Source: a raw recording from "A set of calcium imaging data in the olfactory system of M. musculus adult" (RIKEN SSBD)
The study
The authors use in vivo two-photon GCaMP imaging in adult mice at several stages of the olfactory system, comparing activity during nasal airflow (natural breathing, artificial sniffing or continuous flow) and during odors at several dilutions.

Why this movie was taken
It is one trial of a series pairing two odors (guaiacol, acetophenone) with periodic or continuous airflow. This one is guaiacol 1:1000 with continuous airflow in place of sniff pulses; odor, dilution and airflow are inferred from file labels, and the odor itself may be pulsed. The tissue is olfactory bulb, mitral/tufted cells (dendrites in glomeruli, inferred); the GCaMP variant is not recorded. Both panels show the same 509 x 24 µm strip, 0.66 µm per pixel. Top, gray: fluorescence. Bottom: dF/F against the mean of 47-52 s, blurred by 4 µm (black no change; red, yellow, white increasing; blue, cyan decreasing). 207 frames, 0.106 s apart, each the mean of 3 scans, cover 47.0 to 68.8 s of a 76 s recording. Odor onset was not recorded; about 54 s is inferred from sampled trials of the series. Motion and bleaching are uncorrected. The trial was not chosen for its content and may be uneventful.

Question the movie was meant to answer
Does fluorescence along the strip change around the odor period under continuous airflow, and if so where and when?

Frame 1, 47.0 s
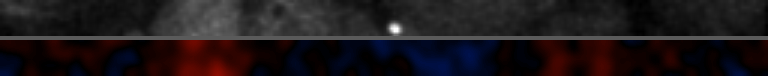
Mitral and tufted cells are the output neurons of the olfactory bulb, and here they are probably seen through their dendritic tufts in glomeruli. In the mouse, sensory neurons expressing the same odorant receptor converge on the same few glomeruli and release glutamate there. The tufts depolarise, calcium enters and GCaMP brightens, while periglomerular and other local interneurons restrain the output. Sniffing normally packages this input into pulses, partly because odor arrives rhythmically and partly because many sensory neurons also respond to the mechanical force of airflow. Continuous flow removes that rhythm, so the trial asks which tufts guaiacol recruits, and whether they hold or adapt, without sniff-locked drive.

The cells are now in the baseline period, before the inferred odor onset. The brightest broad domain, left of centre and roughly 55 µm wide, is about the size of a glomerulus packed with labelled dendrites; the small intense spot near the middle may be a heavily labelled or unhealthy cell body. Calcium is modestly above its baseline mean in the broad domain and more weakly so in a region toward the other end, and slightly below it just beyond the spot. These differences fit ongoing synaptic fluctuation, but noise or slight tissue motion could also produce them, and one frame cannot show an odor response.

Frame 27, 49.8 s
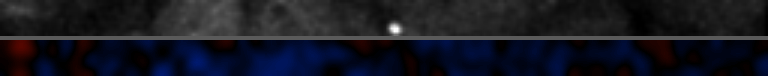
The tufts are still in baseline, and their calcium swings a little up and down with no sustained rise. The brightest domain swings most, within fractions of a second: about 9% above its mean at 47.0 s, 8% below at 48.1 s, 11% above at 48.3 s and 9% below again at 48.8 s. Its neighbour on the side toward the bright spot dips at about 47.4 s, while the first domain is still slightly raised, and is near or above baseline at 48.8 s, when the first is low. Each change fills a domain and stops near the dim gap between them, which makes independent pixel noise less likely and fits two separate glomeruli. In other work, tufts within one glomerulus share sensory input and are coupled electrically and by glutamate, so spontaneous activity tends to move them together.

By 49.8 s a weak decrease spans much of the strip, perhaps a shared lull in drive or slight focus drift; the spot's steady position argues only against large sideways motion. These swings set the level an odor response must exceed.

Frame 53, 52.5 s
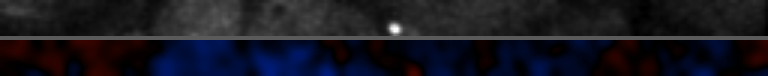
The tufts of the domain brightest at rest fire one brief spontaneous burst, while the strip as a whole remains in baseline before the inferred odor onset. Their calcium climbs to about 22% above its mean at 51.8 s and is back near it by 52.0 s. The burst fills the domain and stops at the dim gap, and the neighbour moves by only a few percent. A shared sensory or recurrent input within one glomerulus would do this, and the dim gap with independent activity on either side favours two glomeruli. No odor is needed, so a rise of this size and length in this domain cannot by itself be called a guaiacol response.

The broad dip at 49.8 s was brief. By 50.1 s calcium is slightly above its mean along much of the strip, and the neighbour stays about 5 to 10% up through most of the next second. Such a quick reversal argues against slow drift or bleaching, though small focus changes with breathing or heartbeat remain possible. At 52.4 to 52.5 s both domains sit slightly low, and the tissue just beyond the bright spot rises briefly at 52.1 s, all within the usual baseline scatter.

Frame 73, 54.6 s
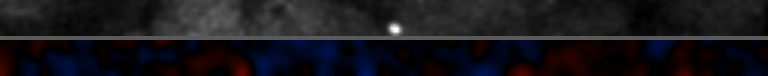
The tufts show no sustained calcium rise as the inferred odor onset, about 54 s, passes. By 54.6 s only weak, patchy deviations remain, including a small increase in the brightest domain beside the dim gap, too brief so far to call a response. Odor may not yet have reached the epithelium, since the onset is only inferred, or these glomeruli may respond weakly to guaiacol.

The domain brightest at rest fluctuates most: its calcium stays slightly low for most of the interval and falls to about 17% below its mean at 54.1 s, recovering within 0.2 s. The dip fills the domain and stops near the dim gap, while the neighbour is close to its mean. A brief loss of spontaneous drive or a burst of local inhibition could do this; a focus change would have to be confined to one domain. This independence favours separate glomeruli.

The tissue just beyond the bright spot moves less, below its mean at 52.8 s, about 4% above at 53.2 s, and below again at 53.6 and 54.3 s, no more than ordinary baseline scatter.

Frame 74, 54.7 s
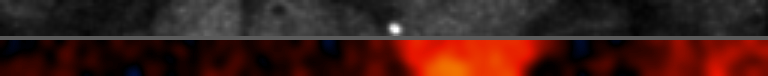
The tufts just beyond the bright spot are abruptly activated, in what is probably the first guaiacol response of the trial. Within one 0.1 s frame their calcium goes from near baseline to a strong rise filling about 90 µm, visible in the fluorescence itself and far above earlier swings. The size and fairly sharp borders fit one glomerulus, where sensory neurons sharing a receptor release glutamate together and, in other work, electrical and glutamatergic coupling helps tufts fire in near synchrony. Dendritic calcium entry then probably brightens GCaMP. The far end of the strip rises more weakly, perhaps a second, less sensitive glomerulus.

The brightest domain and its neighbour rise only faintly, so resting brightness does not predict recruitment. Their faint gain could be weak input, scattered light or slight focus movement, but focus alone poorly explains so local a jump. The timing favours the earlier suggestion that odor had not yet arrived at 54.6 s; one frame cannot show whether the response holds.

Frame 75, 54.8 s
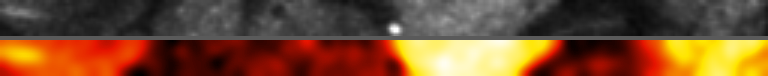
Guaiacol is probably now recruiting a second and third group of tufts, while the first response keeps growing. Calcium in the tufts beyond the bright spot climbs from about 36% to more than double its baseline and fills about 100 µm. The far end follows with a strong rise, so my suggestion that it is less sensitive looks premature: it may simply lag. At the opposite end, tufts near baseline at 54.7 s are now clearly raised across nearly 100 µm, strongest along a thin streak that was only faint at rest, probably a dendrite.

This staggering over about 0.1 s fits glomeruli whose receptors differ in affinity, each crossing threshold as odor concentration climbs. Odor reaching parts of the epithelium at different times could do the same.

The brightest domain and its neighbour rise only weakly, with the bright spot still in place, so a shared focus shift is a poor explanation. Their receptors probably bind guaiacol poorly, or interneurons suppress them; scattered light may supply some of their gain.

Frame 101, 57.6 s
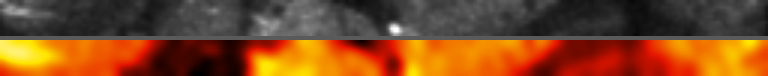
The tufts beyond the bright spot and at both ends are being driven in regular pulses about 0.6 s apart, although the airflow is continuous. Their calcium more than doubles together at about 54.9, 55.6, 56.1, 56.7 and 57.4 s and falls between peaks to roughly 40 to 50% above baseline, so by 57.6 s it is dropping toward the next trough. The rhythm was absent before the response and starts with it, so guaiacol delivered in pulses is the likeliest pacemaker, although the valve is not recorded. Sister trials support this: periodic airflow makes resting tufts pulse at this rate, and continuous airflow does not. Independent interneuron feedback would hardly lock separate glomeruli so tightly.

The brightest domain's neighbour behaves differently. It climbs in steps over about 1.5 s to nearly 60% by 56.2 s, then holds with only a small ripple, so my suggestion that its receptors bind guaiacol poorly looks wrong. In other work, some glomeruli receive tonic glutamate and others rhythmic glutamate from the same odor (PMC8059884); slow recurrent excitation or slow calcium clearance could also smooth it.

The brightest domain reaches 27% at 55.3 s, when the pulsing tufts are in a trough, so it probably has a weak input of its own. Its later rises in step with the pulses are no larger in raw fluorescence than those in nearly unlabelled gaps, so scattered or out-of-focus light may cause them. The sharp step at the dim gap strongly favours separate glomeruli.

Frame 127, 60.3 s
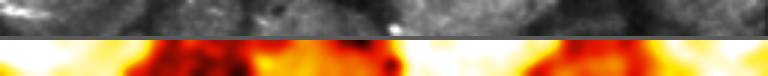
The tufts at both ends and beyond the bright spot keep following the pulses with little run-down. Their calcium peaks again at about 57.9, 58.5, 59.1, 59.7 and 60.3 s, making ten pulses since onset at an even spacing of 0.60 s. Between peaks it falls to about 40 to 50% above baseline. The tenth peak in raw fluorescence is within about 15% of the first, so neither the sensory neurons nor the tufts adapt much over six seconds. Such evenness fits machine-paced odor pulses better than breathing or independent interneuron feedback.

The neighbour of the domain brightest at rest holds at roughly 40 to 60%, sagging slightly, with a ripple of only about 5% that lags the others by 0.1 s. Its input is probably more tonic, or slow recurrent excitation bridges the troughs.

The domain brightest at rest rises weakly at most pulses and dips just below baseline in some troughs, most clearly at 59.4 s. The rises may be scattered light from active tufts; the dips, about 6% at most, are no larger than its swings before odor, so inhibition is possible but not shown.

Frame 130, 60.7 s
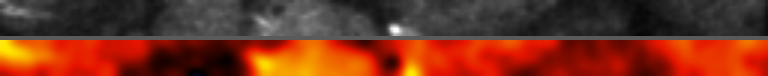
The tufts at both ends and beyond the bright spot are rapidly losing calcium after the tenth pulse. Over about 0.3 s they fall together from more than double baseline to about 30 to 40% above it. Beyond the spot this is already lower than any trough since onset, just when the next rise should begin. Sensory drive has probably dropped and calcium is being pumped out or buffered; inhibition could hasten this. So fast a fall also shows that GCaMP here can follow each 0.6 s pulse.

The neighbour of the domain brightest at rest only eases, from about 50% to 45%. Its steadiness argues against focus drift and suggests tonic or recurrent drive. The end streak and a small patch beside the spot stay highest, perhaps individual dendrites with slower calcium clearance.

The domain brightest at rest drops in step to near baseline, compatible with scattered light or weak shared input.

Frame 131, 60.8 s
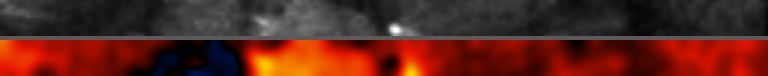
The eleventh pulse does not arrive, so guaiacol delivery has probably stopped. The tufts at both ends and beyond the bright spot should now be climbing again, yet they keep losing calcium, and in one 0.1 s frame the region beyond the spot falls from about 31% to 15% above baseline. Calcium is probably being pumped out or buffered with no new sensory drive. The end streak now fades with its surroundings, which weakens my suggestion that it clears calcium more slowly; the small patch beside the spot still holds.

The domain brightest at rest slips just below its baseline mean over much of its width, as in the 59.4 s trough. Lingering interneuron inhibition could do this, but the average change of about 2% is well inside its resting swings. The neighbour stays strongly active right up to the dim gap, so light scattered from it probably contributes little here. Its steadiness also continues to suggest tonic or recurrent drive.

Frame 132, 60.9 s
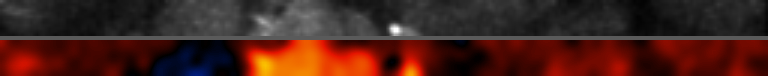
The tufts at both ends are now close to rest, and the tissue just beyond the bright spot reaches baseline in places, so the pulsed response is ending across all three regions. Both ends lose about half their remaining calcium in this 0.1 s, to 11 to 13% above baseline, and the tufts beyond the spot fall to about 7%. So parallel a decline fits sensory drive lost everywhere at once, followed by calcium clearance. The patch beside the spot shrinks and dims slightly but still stands above its surroundings.

The neighbour of the domain brightest at rest stays strongly active while the others empty, supporting its own tonic or recurrent drive. The domain brightest at rest remains slightly below baseline, with little further change. Two frames in a row make single-frame noise less likely and could reflect lingering inhibition, but the dip is still within its resting swings.

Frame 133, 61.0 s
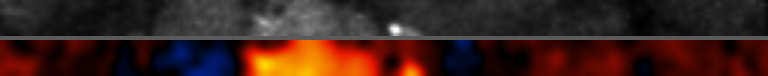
The last pulse has now nearly drained from the recruited tufts, and the fall is slowing. The end with the streak loses a little more calcium and reaches baseline in patches, while the far end stays faintly raised with small gaps. This tapering fits the tail of calcium clearance after sensory drive stops. A small area beyond the bright spot dips just below its mean. Brief inhibition could do this, but the dip is no larger than the baseline swings.

The neighbour of the domain brightest at rest stays strongly active, at about 42%, and the patch beside the spot holds too. The patch followed each pulse with large swings like the tufts beyond the spot, whereas the neighbour hardly pulsed, so the patch probably belongs with those tufts, perhaps a dendrite that clears calcium slowly. Between patch and neighbour, the spot itself stays near baseline, as a heavily labelled, unresponsive cell body might. The domain brightest at rest remains slightly low, still compatible with lingering inhibition or with an ordinary resting swing.

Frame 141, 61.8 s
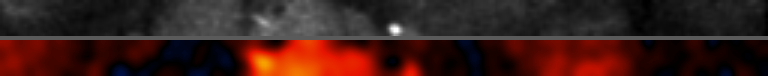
The pulsed response has ended, and two groups of tufts remain active after it. The neighbour of the domain brightest at rest loses calcium gradually, from about 42% to 32% over 0.8 s, far slower than the drop that ended the pulses elsewhere. Tonic or recurrent drive is probably weakening, though slow calcium clearance is possible. The patch beside the spot also declines, faster for its size, as a slowly clearing dendrite would.

The other group, about 55 µm wide between the tufts beyond the spot and the dark gap near the far end, gains calcium after its pulses have stopped, from about 7% at 61.1 s to nearly 20% at 61.4 s, then varies but stays raised. Its edge at the gap suggests one glomerulus, perhaps with delayed recurrent excitation or odor lingering near its receptors. The end with the streak creeps up to about 8% by 61.6 s while the far end does not, so this is no return of the shared pulses.

The domain brightest at rest dips to about 15% below baseline at 61.2 s and recovers by 61.5 s. A dip of about half a second fits transient inhibition, although dips this deep also occurred before odor and slight focus movement remains possible.

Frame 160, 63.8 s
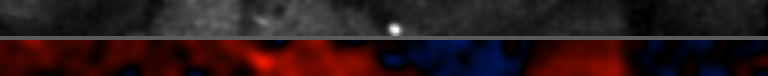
No pulse returns, so guaiacol drive has probably ended, and the tufts now show only slow after-activity. About five more pulses would have fitted since 60.9 s, yet the far end stays near baseline. The end with the streak is weakly raised, up to about 13% at 62.5 s, without a matching far-end rise. The neighbour of the domain brightest at rest empties slowly, from about 32% to 14% over 2 s with a slight rebound at 63.5 s. The group by the dark gap peaks near 21% at 61.9 s and is still about 12% up at 63.8 s. Fading recurrent excitation or slowly clearing odor could do both. The patch beside the spot has nearly faded by 63.2 s, ahead of the neighbour, which argues against a shared glomerulus.

The domain brightest at rest is low for most of 61.9 to 63.4 s, then jumps above baseline at 63.6 s. With no pulse just before, this dip is not tied to pulse endings; spontaneous loss of drive or lateral inhibition is possible.

By 63.8 s, tufts just beyond the spot dip slightly below baseline while the group near the dark gap stays raised. Their sharp border suggests two glomeruli, though one frame cannot establish inhibition.

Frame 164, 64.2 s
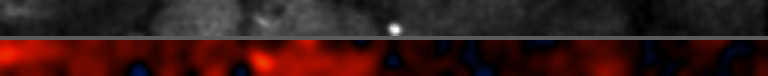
The tufts fluctuate locally rather than returning to shared pulses. The domain brightest at rest and its neighbour gain calcium together, peak at about 23 to 25% at 64.0 s, then ease, the former back to only weak activation by 64.2 s. A brief common synaptic input is likely, though a small focus change could add to it, since most of the strip is slightly raised at that moment. For the brightest domain the rise is no larger than its spontaneous burst before odor.

The tufts just beyond the spot recover to near baseline within about 0.2 s, so any inhibition there was short. The group by the dark gap declines slightly but remains about 9% up. Their border softens without vanishing, still compatible with two glomeruli.

At 64.2 s, calcium rises from about 8% to 14% at the end with the streak, most in its outer 40 µm, and the streak itself looks brighter. Dendrites there, already weakly active, are probably receiving a local burst. The far end and the tufts beyond the spot do not join, so guaiacol's shared drive has probably not returned.

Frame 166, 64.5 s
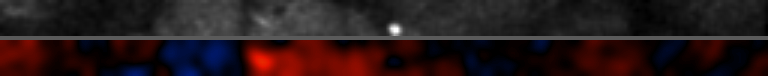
The two neighbouring glomeruli part company again. Calcium in the domain brightest at rest falls from weakly raised through a mixed state at 64.4 s to below its mean across nearly its full width at 64.5 s, while its neighbour strengthens slightly, then eases but stays clearly active up to the dim gap. Any shared input at 64.0 s was therefore brief. The first domain is probably losing drive or being inhibited by interneurons; a focus shift would have to be very local. The neighbour stays most active around a thin bright process beside the gap, possibly a dendrite with its own input, though slight movement of so sharp a structure could exaggerate this.

The burst at the end with the streak fades to weak activation within about 0.3 s, and the far end never joins. That fits a short local input and supports the view that guaiacol's shared drive has ended. The tufts just beyond the spot dip slightly at 64.4 s and largely recover, no more than a baseline swing.

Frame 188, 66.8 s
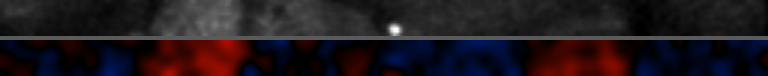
The neighbour of the domain brightest at rest finally falls silent, leaving the group by the dark gap as the last tufts still raised after guaiacol. The neighbour's calcium weakens to about 4 to 7% by 64.9 to 65.1 s, partly recovers to about 10% by 65.5 and 66.0 s, then hovers near baseline from 66.4 s and is there at 66.8 s. Fading tonic input or recurrent excitation could explain this. The thin process by the gap dims with it, as expected of a dendrite in the same glomerulus.

The domain brightest at rest dips at 64.9 and 65.6 s, with a return to near baseline between, rises a little at 66.2 s and more clearly, to about 13%, at 66.8 s while its neighbour stays quiet. Spontaneous drive or release from inhibition is likelier than a delayed odor response, since the domain rose as much before odor.

The tufts by the dark gap stay about 10% up from 64.9 to 66.0 s, fade at 66.4 s and rise again by 66.8 s, a slow after-activity distinct from the pulses. Tufts just beyond the spot are slightly low at 65.2 and 66.8 s, so the border between them recurs, supporting two glomeruli.

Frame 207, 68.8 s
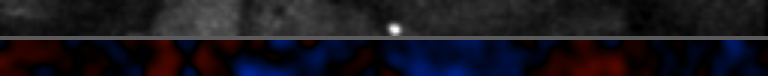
The recruited tufts stay near rest to the end of the clip, so guaiacol's shared drive has not returned. The rise at 66.8 s in the domain brightest at rest was brief: its calcium is about 8% below baseline by 67.1 s, raised at 67.8 s, lowest at 68.5 s and near baseline at 68.8 s. This rules against a delayed sustained response and fits fluctuating synaptic drive. The neighbour is mostly about 5% low and shares only some of these swings, so common input or slight focus movement can explain part of them at most.

The tufts just beyond the spot, among the strongest responders, stay about 6% below baseline. Interneuron inhibition or reduced drive after the odor could cause this. Simple bleaching explains it poorly, because both ends remain at baseline and the tufts by the dark gap sit about 3% above it. The border between those two groups fits two glomeruli.

Under continuous airflow, then, the strip responded from 54.7 s with ten pulses 0.6 s apart at both ends and beyond the spot. The neighbour responded more steadily and outlasted them, and a weaker after-activity by the dark gap lasted until about 67 s.

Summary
Mitral and tufted cells send dendritic tufts into glomeruli, where sensory neurons sharing a receptor excite them with glutamate and interneurons restrain them. GCaMP reports the resulting calcium. From 47.0 to 54.6 s the tufts only fluctuated, most in the domain brightest at rest, which fired a brief burst of about 22% at 51.8 s. At 54.7 s tufts beyond the bright spot rose abruptly across about 90 µm, and by 54.8 s both ends had joined. These three regions then pulsed together ten times, 0.60 s apart, from 54.9 to 60.3 s, more than doubling their fluorescence each time with little run-down. They drained by about 61 s and did not pulse again. The neighbour of the domain brightest at rest climbed over about 1.5 s to nearly 60%, held with only a small ripple, and emptied slowly, nearing baseline by 66.4 s. Tufts by the dark gap rose to about 40% at each pulse, some of which may be scattered light, then stayed 10 to 20% up until about 67 s. The domain brightest at rest rose only weakly. Guaiacol probably recruited glomeruli with different sensitivity and input timing; slight tissue movement may add to the smallest changes.

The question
Yes, fluorescence changes, and where and when are clear: 47.0 s shows baseline, 54.7 s the onset beyond the bright spot, 54.8 s recruitment of both ends, and 54.9 to 60.3 s ten pulses. At 60.8 s the next pulse is missing while the neighbour stays active; at 63.8 s it is weaker, and at 68.8 s no shared response remains. A second guaiacol trial with continuous airflow shows the same pattern. The pulses most likely follow pulsed odor: the 0.6 s rhythm begins and ends with the response, and baseline under continuous airflow lacks it, whereas a periodic-airflow trial pulses at this rate even before odor. Valve timing and breathing were not recorded, and no odor-free trial was compared, so the cause remains an inference.

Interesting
1. Three regions follow every pulse while the neighbour hardly does. It may receive tonic input, as glutamate imaging has shown for some glomerulus-odor pairs (PMC8059884), or have recurrent excitation or slow calcium clearance. I am confident of the difference, not the cause. In acetophenone trials the same neighbour does pulse, so a fixed slow clearance is a less likely explanation. Imaging sensory axon calcium or glutamate alongside the tufts would separate input from local processing.

2. The domain brightest at rest barely joins (60.3 s), yet acetophenone excites it strongly in sister trials, so it is healthy and probably just poorly tuned to guaiacol. Its in-step changes match those in nearly unlabelled gaps, suggesting scattered light. Its dips might be lateral inhibition, but confidence is low, because dips as deep occurred before odor. Repeated trials with a calcium-insensitive reference fluorophore, then local GABA receptor block, would test it.

3. After the odor, tufts by the dark gap stay raised for about 6 s, while tufts beyond the spot end about 6% below baseline (68.8 s). Both recur in the second guaiacol trial, and the unchanged ends argue against bleaching. Recurrent excitation and post-odor inhibition or adaptation are possible. Confidence is moderate for the changes and low for the causes. Longer recordings with blank trials and varied odor durations could show whether they follow odor.

